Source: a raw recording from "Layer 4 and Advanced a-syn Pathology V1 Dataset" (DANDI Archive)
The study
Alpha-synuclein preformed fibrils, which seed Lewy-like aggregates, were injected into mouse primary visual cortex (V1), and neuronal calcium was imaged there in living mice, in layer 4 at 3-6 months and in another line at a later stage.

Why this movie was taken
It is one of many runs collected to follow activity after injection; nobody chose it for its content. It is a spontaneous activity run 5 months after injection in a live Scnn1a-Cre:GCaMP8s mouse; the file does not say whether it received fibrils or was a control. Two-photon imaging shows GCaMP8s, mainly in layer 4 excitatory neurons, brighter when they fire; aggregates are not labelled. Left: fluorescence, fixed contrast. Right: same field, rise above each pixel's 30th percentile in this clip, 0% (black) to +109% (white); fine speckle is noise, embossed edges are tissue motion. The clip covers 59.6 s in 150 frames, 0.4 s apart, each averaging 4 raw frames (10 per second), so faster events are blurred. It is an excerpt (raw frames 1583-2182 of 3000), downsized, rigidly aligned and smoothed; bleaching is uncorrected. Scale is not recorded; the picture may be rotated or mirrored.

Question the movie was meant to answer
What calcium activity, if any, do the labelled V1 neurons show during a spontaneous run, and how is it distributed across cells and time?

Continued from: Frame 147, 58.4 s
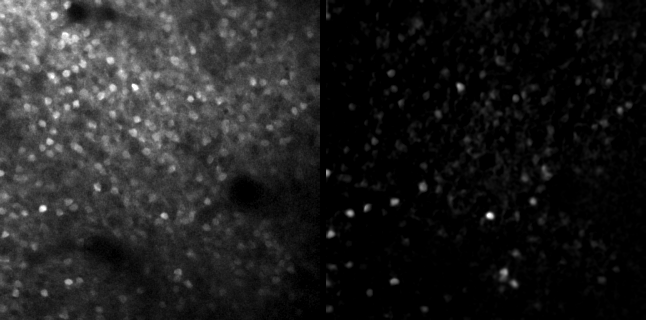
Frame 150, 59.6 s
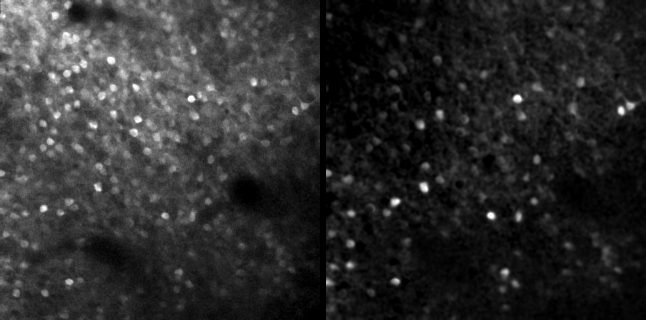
Layer 4 dips into a brief lull at 58.8 s, then recovers within a second, and the clip ends with scattered neurons rising together. One soma, faint at 58.8 s, strengthens by 59.2 s and reaches the top of the range by 59.6 s. A close pair at the field's edge rises mainly in the last step, one cell more strongly, and a thin process, probably a dendrite, shows beside its partner. These rises appear in raw fluorescence too, suggesting bursts. Many of the strongest cells had already been active a few seconds earlier, so this recovery partly re-engages the previous group. The soma that outlasted the 54.8 s group stays high throughout, probably still spiking, while another in the brightly labelled region fades.

The tissue between cells brightens with this recruitment, by nearly 20% in 0.8 s, sparing the vessel shadow and the brightest tissue. The tissue hardly moves over these steps, so shared input driving somata and neuropil together is the likeliest reading; newly visible processes could also mean a small focus change.

Across the clip, firing stays sparse and changes hands, with short lulls and overlapping recoveries but no population-wide somatic burst.

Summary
Layer 4 excitatory neurons in V1 integrate thalamic and recurrent excitation, with local inhibition limiting their firing. Spikes admit calcium, which brightens GCaMP8s; calcium clearance then dims the cell. Here a scattered minority, typically about 7% of the sampled somata, was clearly raised at any moment, and its membership kept changing. At 0.0 s a few dozen somata were modestly raised. At least five strong onsets clustered at 11.6 s and at least four at 21.6 s, more than independent firing would predict; both accompanied the largest tissue displacements. Those cells then decayed separately. Activity thinned near 1.2, 26.8, 40.4, 48.4 and 58.8 s, most deeply at 26.8 s, when only two or three sampled somata stood out. Mostly different neurons led the recoveries at 28–30 s and 42.4 s, whereas the last, at 59.6 s, largely re-engaged cells active shortly before. Some cells brightened for about a second; others stayed high for several, notably a central neuron from 42.4 to 47.2 s, probably through continued spiking. The tissue between somata brightened and dimmed with the number of active cells, dropping by up to about a fifth in the deepest lull, usually without displacement or loss of sharpness, so part of the haze is probably shared activity in dendrites and axons.

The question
The movie largely answers it. It clearly shows spontaneous somatic calcium activity that is sparse, scattered and mostly asynchronous, without a population-wide burst. The strong cells at 12.4, 34.0, 47.2 and 59.6 s hardly overlap, and many rises also appear in raw fluorescence. Onsets within 0.4–1 s and decays over one to several seconds fit spiking and calcium clearance. Coordination is weak but present: pairs of active cells correlate slightly above chance, onsets cluster at 11.6 and 21.6 s, and somata and neuropil rise and fall together. A coherent neuropil signal with much weaker cell-to-cell correlation is also known in layer 2/3 of V1 (PMC5519560). Blur and a possible focus change near 10.8 and 21.6–24 s limit what can be read there. Spike rates, the source of the shared signal and any effect of alpha-synuclein cannot be read here.

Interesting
1. Lulls in somata and neuropil ended within about a second, as at 27.6, 49.2 and 59.2 s. Slowly varying arousal or shared drive could cause this. Confidence that the lulls are largely neural is moderate: the tissue stayed sharp and in place, and other spontaneous recordings in this dataset show similar dips, but a general brightness change is not fully excluded. Test the whole run with pupil, running and axial-motion records.

2. The two clustered onsets came with tissue displacement, so movement may recruit layer 4 cells, or distort the record. Confidence is low with two cases; in another study, V1 excitatory cells were largely unresponsive to locomotion in darkness (PMC5030095), and lighting here is unknown. Running records and an unlabelled structural channel would separate the two.

3. Calcium durations differed widely, and close neurons often diverged, as at 35.2–36.8 s, though an edge pair brightened together at 57.2 s. Prolonged spiking is likely in the long events, but slow clearance or indicator buffering is possible. Nearby pairs were not clearly more correlated than distant ones, though few were available. Cell-attached recording and single-cell photostimulation could test both, and known treatment groups would show whether pathology matters.

